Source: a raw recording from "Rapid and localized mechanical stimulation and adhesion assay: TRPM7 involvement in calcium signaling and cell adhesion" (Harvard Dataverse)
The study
The authors vibrate the soft gel beside human umbilical vein endothelial cells (HUVECs) with a glass probe and image intracellular calcium. One series varies the gel coating; another compares TRPM7 siRNA with non-targeting siRNA.

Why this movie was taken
It is one of many single-field recordings collected to compare conditions. This one (dish 1, cell 7) is from the fully fibronectin-coated control group: 20 kPa polyacrylamide, Sulfo-SANPAH-activated, no siRNA, 37 C. Left: DIC. Right: same field, YPet/ECFP ratio of the Cameleon sensor (higher = more calcium), log scale: blue <=1.5, cyan 2.0, green 2.7, yellow 3.7, red >=5. Brightness follows sensor fluorescence; colour in dim areas is unreliable. 40x widefield; pixel size not recorded (about 0.4 µm, inferred). 13 unevenly spaced frames at 0, 30, 60, 90, 120, 203, 208, 218, 228, 238, 268, 298 and 328 s. The stimulus falls in the unfilmed gap between frames 5 and 6: the probe is set about 6 µm from the cell edge, vibrated briefly (about 207 Hz) and lifted. Its position is not logged. Channels were smoothed, background-subtracted and aligned; no bleach or drift correction.

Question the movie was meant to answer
Does the calcium ratio differ before and after the stimulus, and if so, where and for how long?

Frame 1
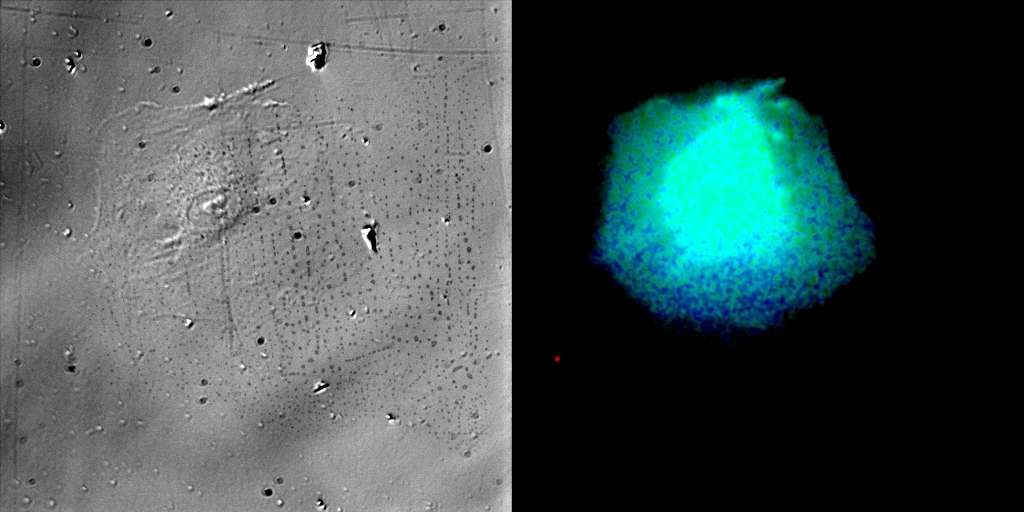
This is a single, well-spread endothelial cell on a fibronectin-coated gel, with no sensor-expressing neighbour in the field. DIC shows its nucleus, the granular cytoplasm around it, a thin lamella, and a ridged, spiky margin on one side that is probably folded or contracted membrane. Integrins should grip the fibronectin and couple it to actomyosin, so that gel movement pulls on the cell.

Endothelial cells generally hold resting cytosolic calcium near 100 nM, with pumps exporting it or loading it into the ER. A pull could raise it by opening stretch-sensitive channels such as TRPM7, the candidate in this study, or by releasing ER stores. Cameleon reports this: calcium-bound calmodulin folds onto its M13 peptide, bringing ECFP and YPet together and raising FRET. The experiment asks whether brief gel vibration changes that ratio, and where.

The cell now appears to be at rest. Around the nucleus the ratio is nearly uniform at about 2, with no hot spot or wave. That region is bright probably because the cell is thicker there and holds more sensor, not because calcium is higher. The thin lamella is speckled between low and moderate ratios, but its signal is too weak to establish a real calcium gradient. Later baseline frames must show whether this level is steady.

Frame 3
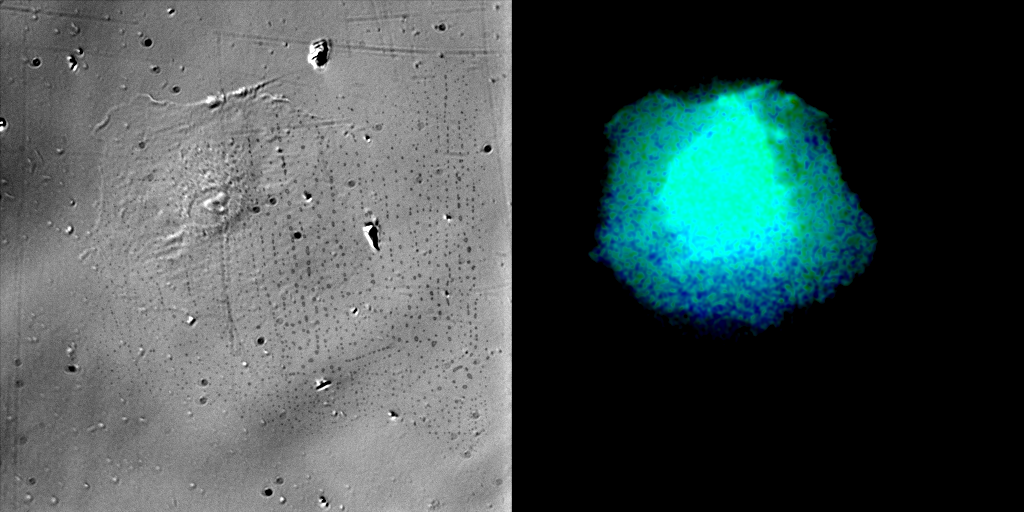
The cell keeps its cytosolic calcium at rest through about the first minute, while its edge keeps remodelling. The ratio around the nucleus stays near 2 in all three baseline frames, with no hot spot or wave, so calcium entry and leak are probably balanced by the pumps. Frames about 30 s apart could still miss a brief transient. The lamella's speckle reshuffles without a consistent trend and remains too noisy to read as local calcium signals.

The ridged margin is active: its spike shortens slightly, and wavy folds become clearer along the edge on either side of it, most obviously at the neighbouring corner. These are probably membrane ruffles, which in other spreading cells come from Rac- and Arp2/3-driven actin assembly lifting poorly attached lamella. The nucleus and its granules get no sharper meanwhile, so the folds themselves have changed. This remodelling precedes the vibration, so later edge movement alone cannot be credited to the stimulus.

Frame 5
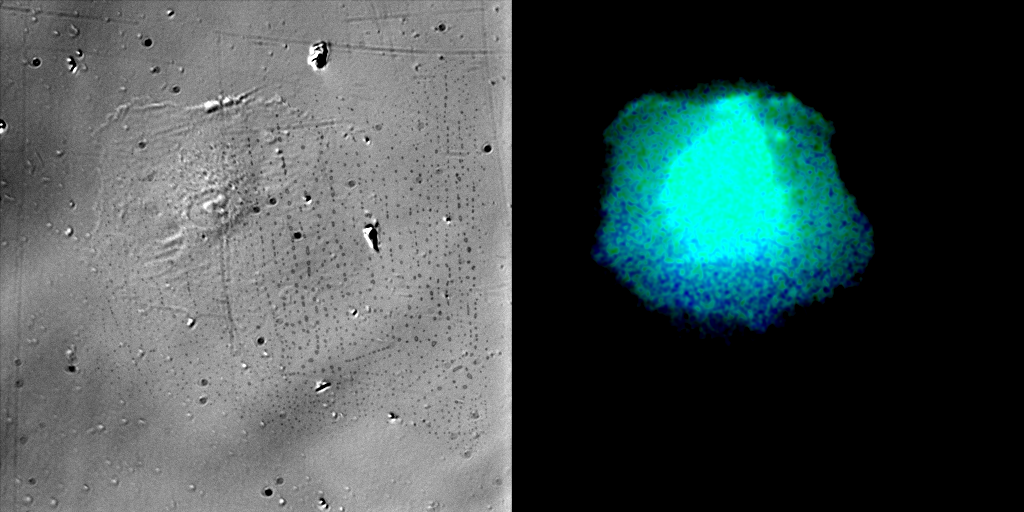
The cell still holds its calcium at rest while the ruffling margin pulls in its spike. The ratio around the nucleus stays near 2, without a hot spot or wave, and the lamella only flickers. By the listed acquisition times this is the fifth frame, 120 s, so it completes a steady two-minute baseline for this cell: the average over the thin lamella far from the ruffles has varied by only about 1%. It does not exclude brief transients between frames.

The spike shortens first and then no longer projects beyond the sensor-filled edge, and its ridge shortens in DIC too. Alongside it, the thin wavy folds become broader and more broken, and the corners on either side have crept outward by roughly 2 to 3 µm since the start. Probably actomyosin contraction, or loss of adhesion at the tip, draws the spike in while actin assembly reshapes the ruffles and pushes the corners out. Nuclear detail stays equally sharp, so defocus does not explain the thickening. The spike retracts without a detectable calcium rise, so remodelling on this scale does not by itself raise calcium visibly.

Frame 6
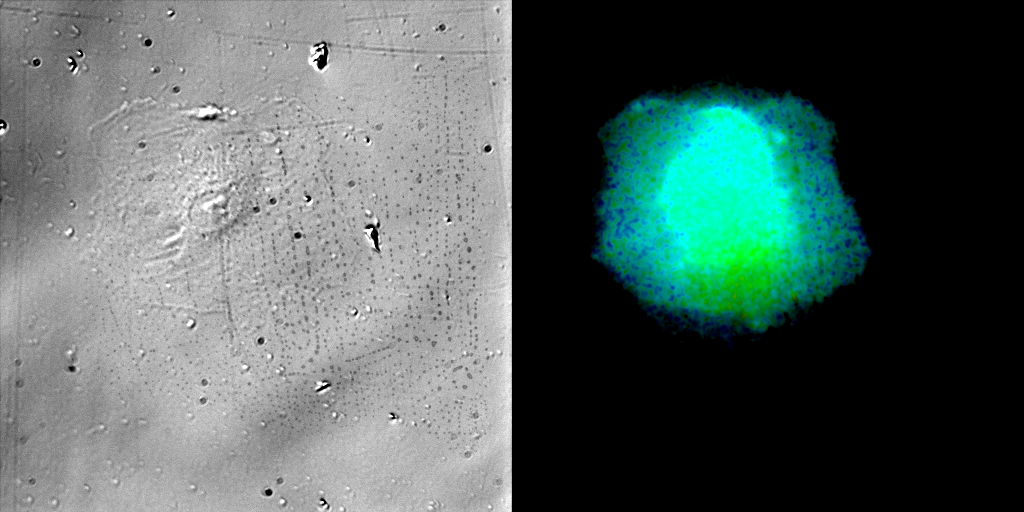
The cell now has a local calcium rise on the side opposite the ruffled margin. By the listed times this is the sixth frame, 203 s, the first after the vibration. In the responding lamella the ratio climbs from about 1.9 to 2.4 on average and 2.7 at its centre. The strong part runs from that edge almost to the nucleus; a weak rise of about 4% reaches over the nucleus itself, and beyond it the cell stays at its resting ratio. The patch far exceeds the baseline speckle, and a ratio should largely cancel changes in thickness.

Probably the gel pulled on adhesions here, opening stretch-sensitive channels such as TRPM7, while buffers and pumps limited calcium's spread. In earlier HUVEC vibration work, removing outside calcium abolished most responses, and blocking ER refilling or phospholipase C left mainly local ones near the probe (PMC3203865). A local rise therefore fits entry with little ER amplification, though local ER release is not excluded and the probe position is unlogged. One snapshot cannot show whether the rise is spreading or fading.

Across the unfilmed gap the sensor-rich region at the ruffled margin has withdrawn by about 3 to 4 µm into a rounded end, and a corner on one flank has drawn in by about 3 µm. Either could have come before, during or after the vibration.

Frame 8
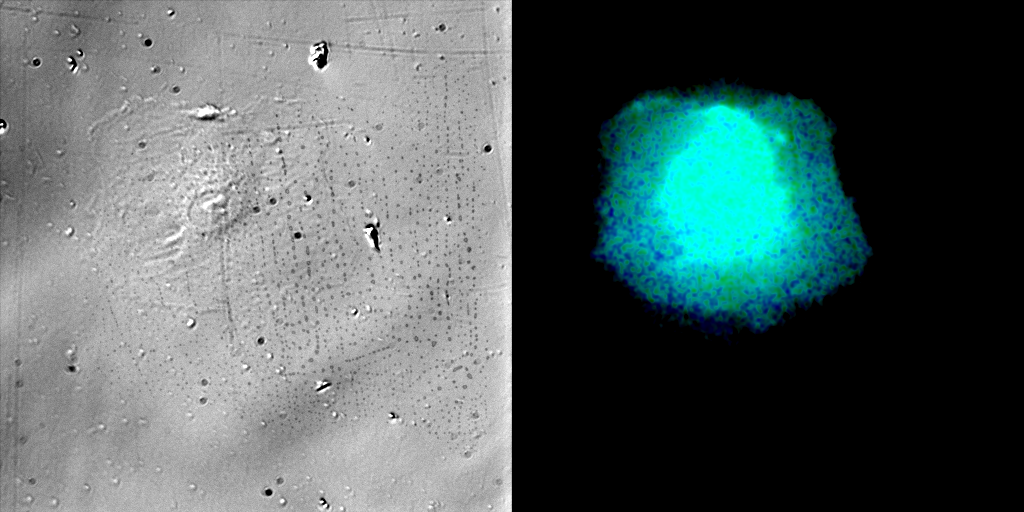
The cell clears most of its local calcium rise within seconds. By the listed times these frames are 208 and 218 s: the patch has lost about 60% of its elevation only 5 s after it was first seen, and about three quarters by 218 s, when a smaller coherent patch still stands about 6% above baseline. The patch shrinks and dims in place while the slight rise over the nucleus disappears, so no wave crosses the cell in these frames. An earlier, larger peak or faster spread could have passed unfilmed.

Whatever source fed the rise has probably largely shut, whether stretch-sensitive channels or ER release, leaving SERCA and plasma-membrane pumps, buffering and diffusion to remove the calcium. This rapid recovery argues against a lasting membrane tear, though a quickly sealed one remains possible.

The cell keeps its spread outline on the responding side, so no gross retraction accompanies the signal. At the ruffled margin the sensor-rich end holds its position, so its withdrawal has paused as calcium falls.

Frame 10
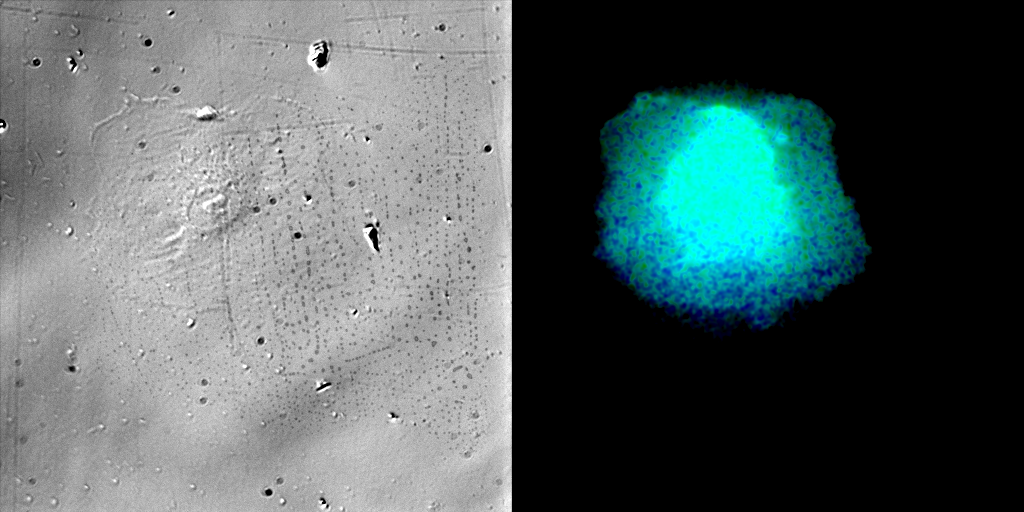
The cell finishes clearing its local calcium rise, and nothing restarts it in these two frames. By the listed times they are 228 and 238 s. At 228 s the lamella opposite the ruffled margin keeps only about 2% of elevation, less than a tenth of what was first caught, and by 238 s it is back within its baseline range. The visible response therefore lasted roughly 25 to 35 s after it was first caught, with a fast initial fall and a slower tail. Such a tail would fit pumps working more slowly as calcium nears rest, while buffers release what they bound. This lamella again reads slightly lower than its surroundings, but it did so before the vibration too, so this is its resting appearance and not an undershoot.

The nuclear region stays near 2, so no delayed wave or oscillation follows in these frames.

At the ruffled margin, the folds along one corner sharpen into a more continuous line and the ridge shrinks further, while nuclear detail keeps the same sharpness. Actin-driven remodelling thus probably continues as calcium returns to rest.

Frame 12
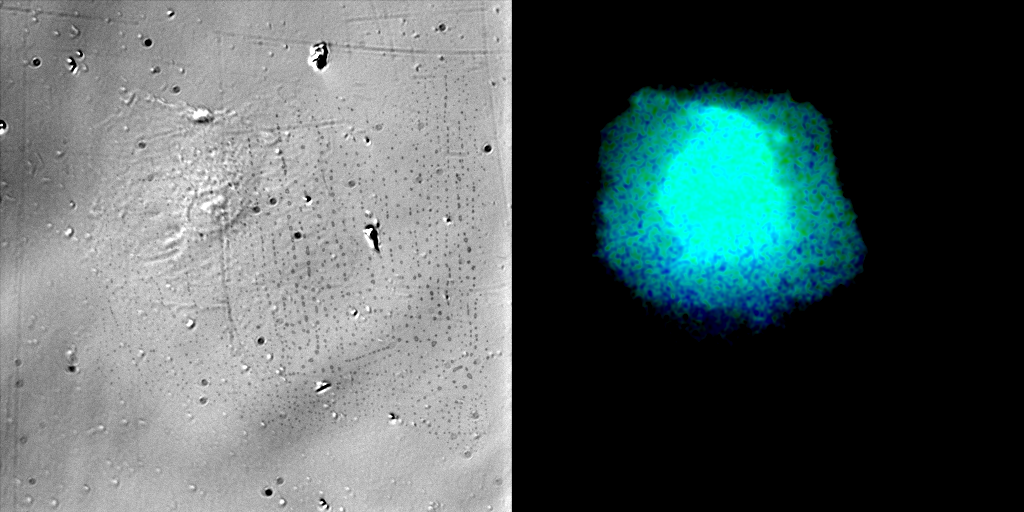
The cell is essentially at rest a minute and a half after the response was first caught, but its responding lamella may have flickered once more. By the listed times these frames are 268 and 298 s. At 268 s the same lamella reads about 3% above baseline as one coherent patch, roughly an eighth of the rise first caught; by 298 s it is back at baseline. This could be a small renewed entry or local ER release where the cell was first excited. It rests on one frame, and smaller patches of similar strength appeared before the vibration, so it is only a hint. The lamella never falls below its resting ratio, which argues against an undershoot from overactive pumps. The nuclear region stays near 2.

The ruffled margin keeps remodelling: at 268 s a short sharp fold stands out at its other corner and is gone by 298 s. At the first corner the long fold along the flank fades while a thicker ruffle gathers at the tip, and the edge there advances by about 1 µm. Nuclear sharpness barely changes, so these are probably real actin rearrangements, with one ruffle flattening as another builds.

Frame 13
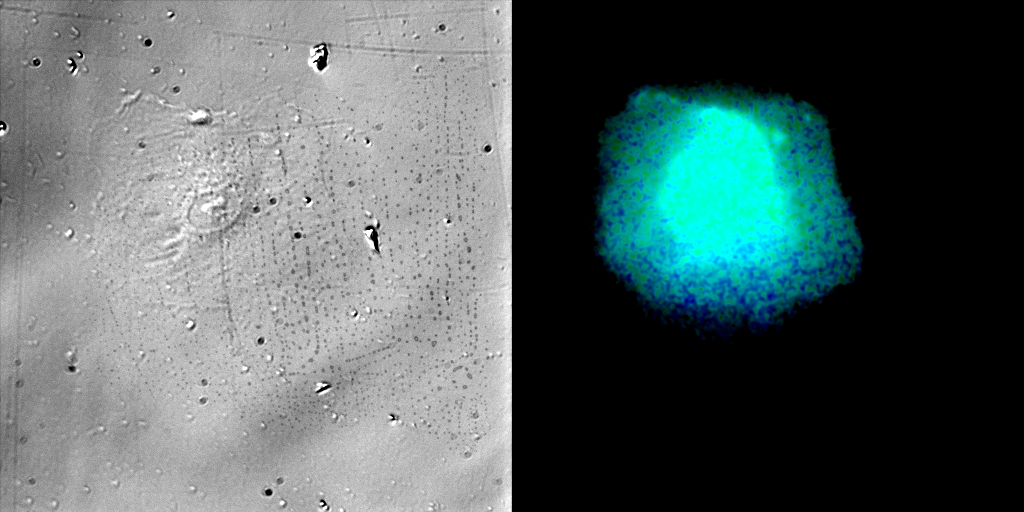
The cell ends the recording with its calcium at rest, about two minutes after the response was first caught. The nuclear region stays near 2, and the lamella that responded is within its baseline range, neither raised nor lowered. The recovery has therefore lasted.

At the ruffled margin the thick ruffle at the first corner grows, and the edge there pushes out by more than another micrometre. The long fold along the flank does not return, and nuclear detail is no sharper than before, so its loss was a real change in the ruffles. The sensor-rich region does not narrow; over the last minute its end has shifted toward the advancing corner, while the opposite flank keeps drawing in slowly. Actin assembly on one side and contraction on the other would probably move the cytoplasm this way.

For this cell, then, the answer is a local, transient rise opposite the ruffled margin, about three quarters gone 15 s after first detection and at baseline by 35 s, with one doubtful faint return at 268 s. Its timing suggests gel vibration caused it, but its onset was unfilmed, and this movie cannot separate TRPM7 entry from ER release.

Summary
This HUVEC grips a fibronectin-coated gel through adhesions, probably integrins linked to actomyosin, so gel movement can pull on its membrane and cytoskeleton. The cell kept its Cameleon ratio near 2 around the nucleus throughout the baseline (0 to 120 s), probably because pumps balanced leak. Meanwhile it drew in a spike at its ruffled margin and pushed out the corners beside it.

In the first frame after vibration (203 s), calcium was raised in the lamella opposite that margin. The ratio there climbed from about 1.9 to 2.4 on average, 2.7 at the centre, and faded across the nucleus, where the rise was only about 4%. The cell had removed about 60% of the rise by 208 s, three quarters by 218 s and over nine tenths by 228 s, and was at baseline by 238 s. No wave appeared. A faint patch, about an eighth of the first rise, may have returned in the same lamella at 268 s.

A plausible sequence is pull, brief channel opening or ER release, then buffering and removal by pumps. The margin was remodelling before and after the signal, while the responding lamella stayed spread.

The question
Yes, the ratio differs, but locally and briefly. The five baseline frames (0 to 120 s) show no comparable patch; 203 s shows a rise strongest from the edge opposite the ruffles up to the nucleus. It fades through 208, 218 and 228 s and is gone by 238 s, 35 s after first detection. Frames at 298 and 328 s show lasting recovery with no undershoot; 268 s holds the one doubtful return.

The movie answers this partly. Place and recovery are clear, but onset, true peak and total duration fall in the unfilmed gap. The probe position is unlogged; two other control recordings also responded at the same side of the field, so the probe probably stood beside this edge. One cell without a sham leaves cause and mechanism unproven.

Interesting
First, the cell retracts its spike during the baseline without a visible calcium rise. Contraction through Rho kinase at resting calcium could explain this. The later withdrawal of its sensor-rich region falls in the unfilmed gap, so its relation to calcium is unknown. I am confident of the retraction, less so of the cause. Faster, membrane-targeted calcium imaging with Rho-kinase or myosin inhibition would test it.

Second, the calcium rise stays mainly in one lamella and never visibly triggers the rest of the cell. In earlier HUVEC vibration work most cells responded globally, and this needed phospholipase C and ER release; blocking either left mainly local responses (PMC3203865). This cell may therefore show entry with little ER amplification. Confinement is fairly sure from 203 s onward, but an earlier wave could be missed. Filming through the stimulus, with SERCA or IP3-receptor block and calcium-free medium, would separate entry, release and clearance.

Third, the cell edge advances by about 5 µm at one corner of the ruffled margin, starting before the stimulus and resuming late. The opposite flank draws in by a similar distance, more than half of it across the unfilmed gap. This could be slow repolarisation, perhaps hastened by the vibration. I am fairly confident of the movement, which exceeds stage drift, but not of its link to the stimulus. Longer membrane-marker imaging with unstimulated controls would test it.

